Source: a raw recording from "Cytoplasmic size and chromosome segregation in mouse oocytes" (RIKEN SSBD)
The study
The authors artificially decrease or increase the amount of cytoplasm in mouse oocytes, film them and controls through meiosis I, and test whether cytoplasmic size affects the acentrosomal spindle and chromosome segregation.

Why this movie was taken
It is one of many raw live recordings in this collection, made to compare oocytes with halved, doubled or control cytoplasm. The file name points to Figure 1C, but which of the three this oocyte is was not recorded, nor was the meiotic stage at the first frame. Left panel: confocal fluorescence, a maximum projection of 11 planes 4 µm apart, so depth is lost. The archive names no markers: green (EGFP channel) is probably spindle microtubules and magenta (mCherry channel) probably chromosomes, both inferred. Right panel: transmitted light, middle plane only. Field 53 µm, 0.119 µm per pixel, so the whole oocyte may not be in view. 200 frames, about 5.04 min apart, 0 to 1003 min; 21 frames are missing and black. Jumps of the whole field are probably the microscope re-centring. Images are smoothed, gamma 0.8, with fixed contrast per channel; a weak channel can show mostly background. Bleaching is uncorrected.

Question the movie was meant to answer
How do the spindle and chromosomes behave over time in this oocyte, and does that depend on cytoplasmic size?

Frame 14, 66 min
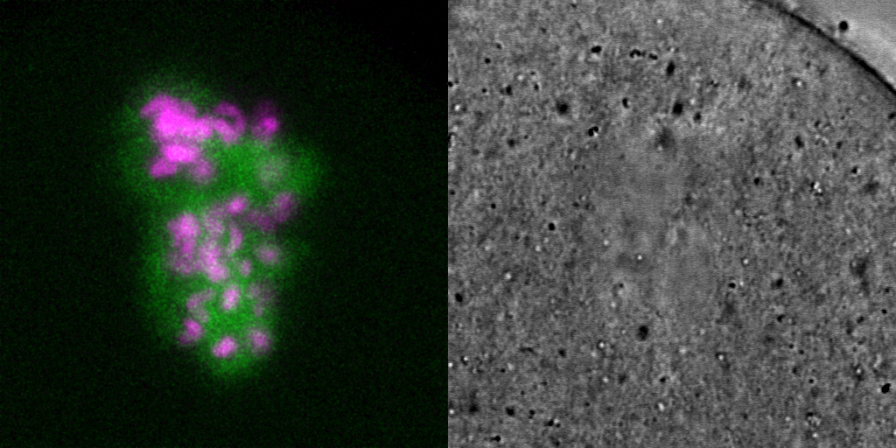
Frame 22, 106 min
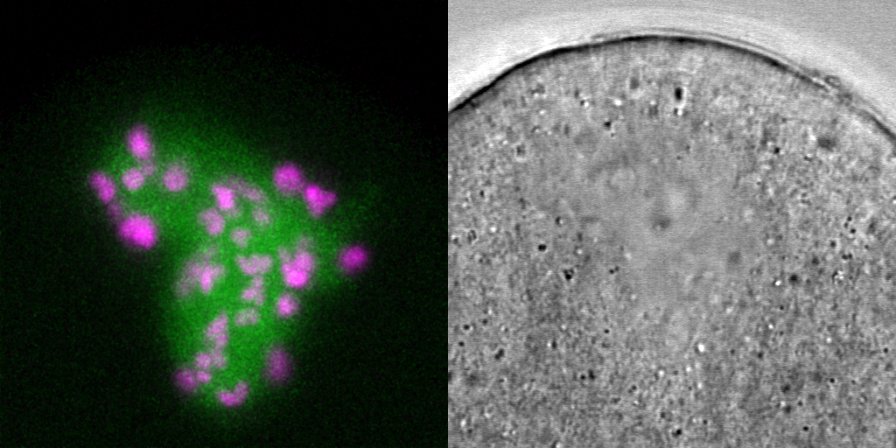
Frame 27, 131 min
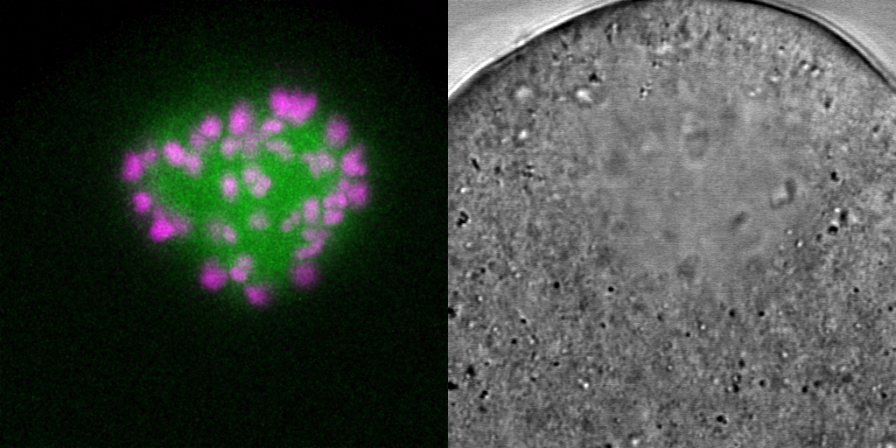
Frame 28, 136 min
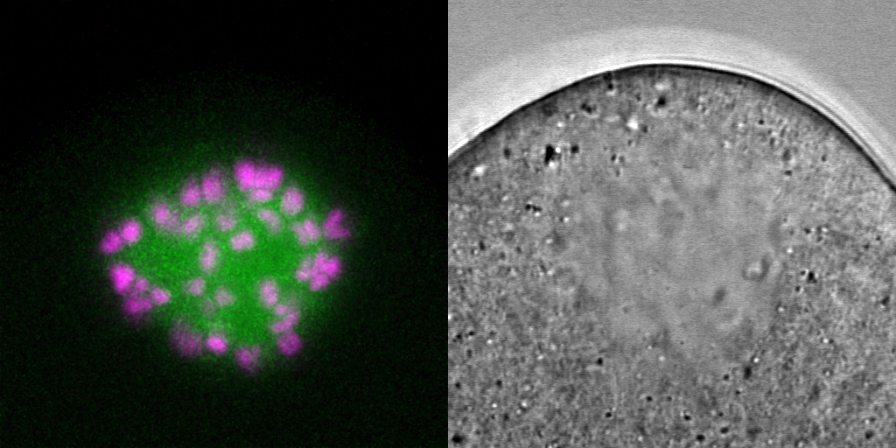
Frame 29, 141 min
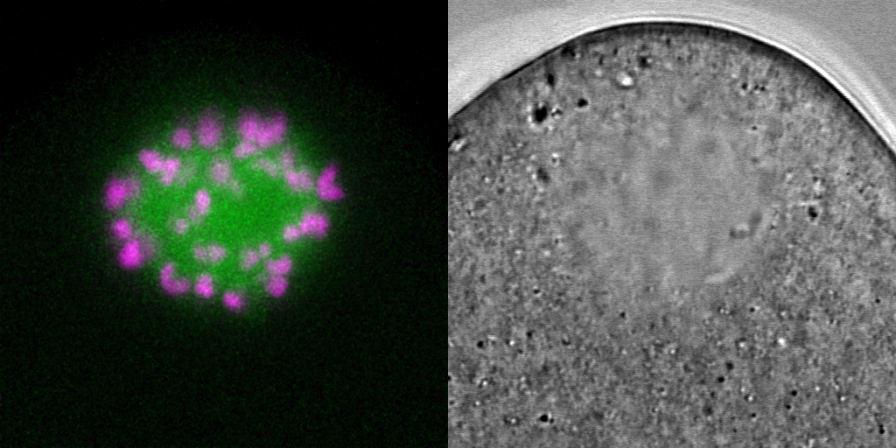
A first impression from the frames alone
Two acentrosomal assemblies fuse into one unpolarised ball before any lasting pole forms. Seen: two chromosome-bearing microtubule masses (55-66 min) become a T (86 min), a wedge (106-111 min) and one near-round ball (131-171 min). The column carrying the lower set shortens toward the arm, and no multipolar figure persists. Inference: without centrosomes there are no dominant poles to compete, so motor crosslinking before pole formation may absorb a second genome. In many centrosomal cells, extra organising centres give multipolar spindles. The merger is clear. The mechanism, and whether the order (merge first, polarise later) is required, are open.

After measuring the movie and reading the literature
Two early egg spindles join into one
In one mouse egg containing two nuclei, two chromosome-carrying microtubule assemblies lengthened into rods, met end-to-side as a T and joined into one compact body, which later divided as a single spindle.

Two tests that the strongest reading needs could not be run: depth-resolved shape, and pole markers. No second two-nucleus oocyte was available. Everything below about merging is 1 of 1.

A mouse oocyte builds its first meiotic spindle without centrosomes. This oocyte holds two nuclei, perhaps from fusing two oocytes (inference; the treatment is not recorded). Its two chromosome sets come from 29 to 15 um apart in about an hour. The microtubule masses touch in projection at 50 min, when neither is yet a rod. By 76-91 min they are two rods, about 23-26 x 6-8 and 25-29 x 10-12 um, forming a T; at 96 min they can no longer be separated.

From 96 to 141 min the figure shortens from 39.6 to 24.3 um while its inscribed circle widens from 13.0 to 19.2 um. Maximum projection could hide tilt, so I rotated a model T with the measured rod sizes: 0 of 150 views reached 17 um. Tilt alone therefore does not explain the change, and the assemblies did join. About twice as many chromosome spots as in one-nucleus movies end on the joint body, and there is one anaphase.

Two parts of the first reader's claim must be narrowed. First, the assemblies were not axis-free: each had a long axis before deep fusion, with chromosomes along it, some drawn out. Contact came before that lengthening, so the order is contact, elongation, fusion, later plate. Second, 'unpolarised ball' is not shown. One-nucleus movie L11 also turns from elongated (1.71) to round (1.12) as its spindle tips end-on, and the area here dips and recovers as tilt could produce. Summed green also falls and recovers, so partial disassembly remains possible.

Other results go against anything special about two nuclei: L2, with one nucleus, makes an early rod and shortens it slowly. In print, control oocytes make a ball first and bipolarise about 4 h after envelope breakdown, while early rods with scattered chromosomes follow raised HSET (PMC5797964). The plate here, at about 280-310 min, is roughly 4 h after breakdown.

Nearest known: spindles around two genomes in zygotes align and merge or appear fused when close (PMC8563290). What is left as new is the end-to-side joining in meiosis I. The cause, including motor crosslinking and whether the order is required, is untested. The source paper could not be read and its Figure 1C may show this.

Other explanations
1. Round outline is an end-on view of a fused but still elongated body: shown possible by L11; the projected area here dips to 351 um2 at frame 31 and recovers to 530 at frame 40, as a tilt would give. For apparent loss of axis, about 40%. 
2. No fusion, only tilt of an unchanged T: excluded for the model T in 0 of 150 views; under 5%. 
3. One assembly dissolves and the other captures its chromosomes: both rods stay bright to frame 20, but the stem is wider and brighter, and summed green falls from 234 to 182 (frames 20-31), then recovers to 236, so partial loss is not excluded. About 10%. 
4. Axis-free masses merge: contradicted by the rods at frames 16-19; about 12%. 
5. Rods shorten by themselves: L2 shortens in about 130 min from 31.4 x 11.8 to 24.8 x 15.2 um; contributory, about 25%. 
6. Marker overexpression favours early rods: untestable, because contrast is set per movie.

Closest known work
Nearest: PMC8563290 (passages opened), bovine zygotes, with mouse zygotes as cited there: two arrays form around two genomes; close ones align, merge or appear fused with a round body and broad poles; distant ones stay apart. Same: two assemblies joining in one cytoplasm. Different: mitosis and parallel alignment. Left as new: the same joining in meiosis I of a two-nucleus mouse oocyte, through an end-to-side T. 
PMC5797964 (passages opened): control mouse oocytes pass through a microtubule ball and bipolarise about 4 h after envelope breakdown; raised HSET skips the ball and scatters chromosomes along an early extended spindle. Same: rods with scattered chromosomes. Different: one nucleus, no merger in the passages read. 
PMC12457643 (passages opened): spherical spindle elongated by KIF11; one nucleus. 
PMC7253481 (passages opened): MI-MII oocyte fusion; no spindle merger in the passages read. 
PMC4728387 (passages opened): nucleus transfer and spindle size. 
Gatlin 2009, spindle fusion in Xenopus extract: recalled only, not found or opened.

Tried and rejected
First script failed on an import. A combined red-green mask blurred the rods. The two-component split was rejected as evidence for rods, since a disc gives 1.96 (two touching discs give 1.02), and was replaced by threshold separation, which fails at frame 20 and gives poor parts at frame 12. The green mask recovers the L2 rod that is visible by eye. My earlier reading that full rounding occurred only in the two-nucleus cell was wrong: L11 also looks round after elongation, by turning end-on. Rod-versus-ball volume agreement was dropped because it assumes circular sections and a sphere. Microtubule mass and exact chromosome number are not measurable in a maximum projection. Ten searches, which match titles and abstracts only, found no report of two meiosis I assemblies from two nuclei merging.

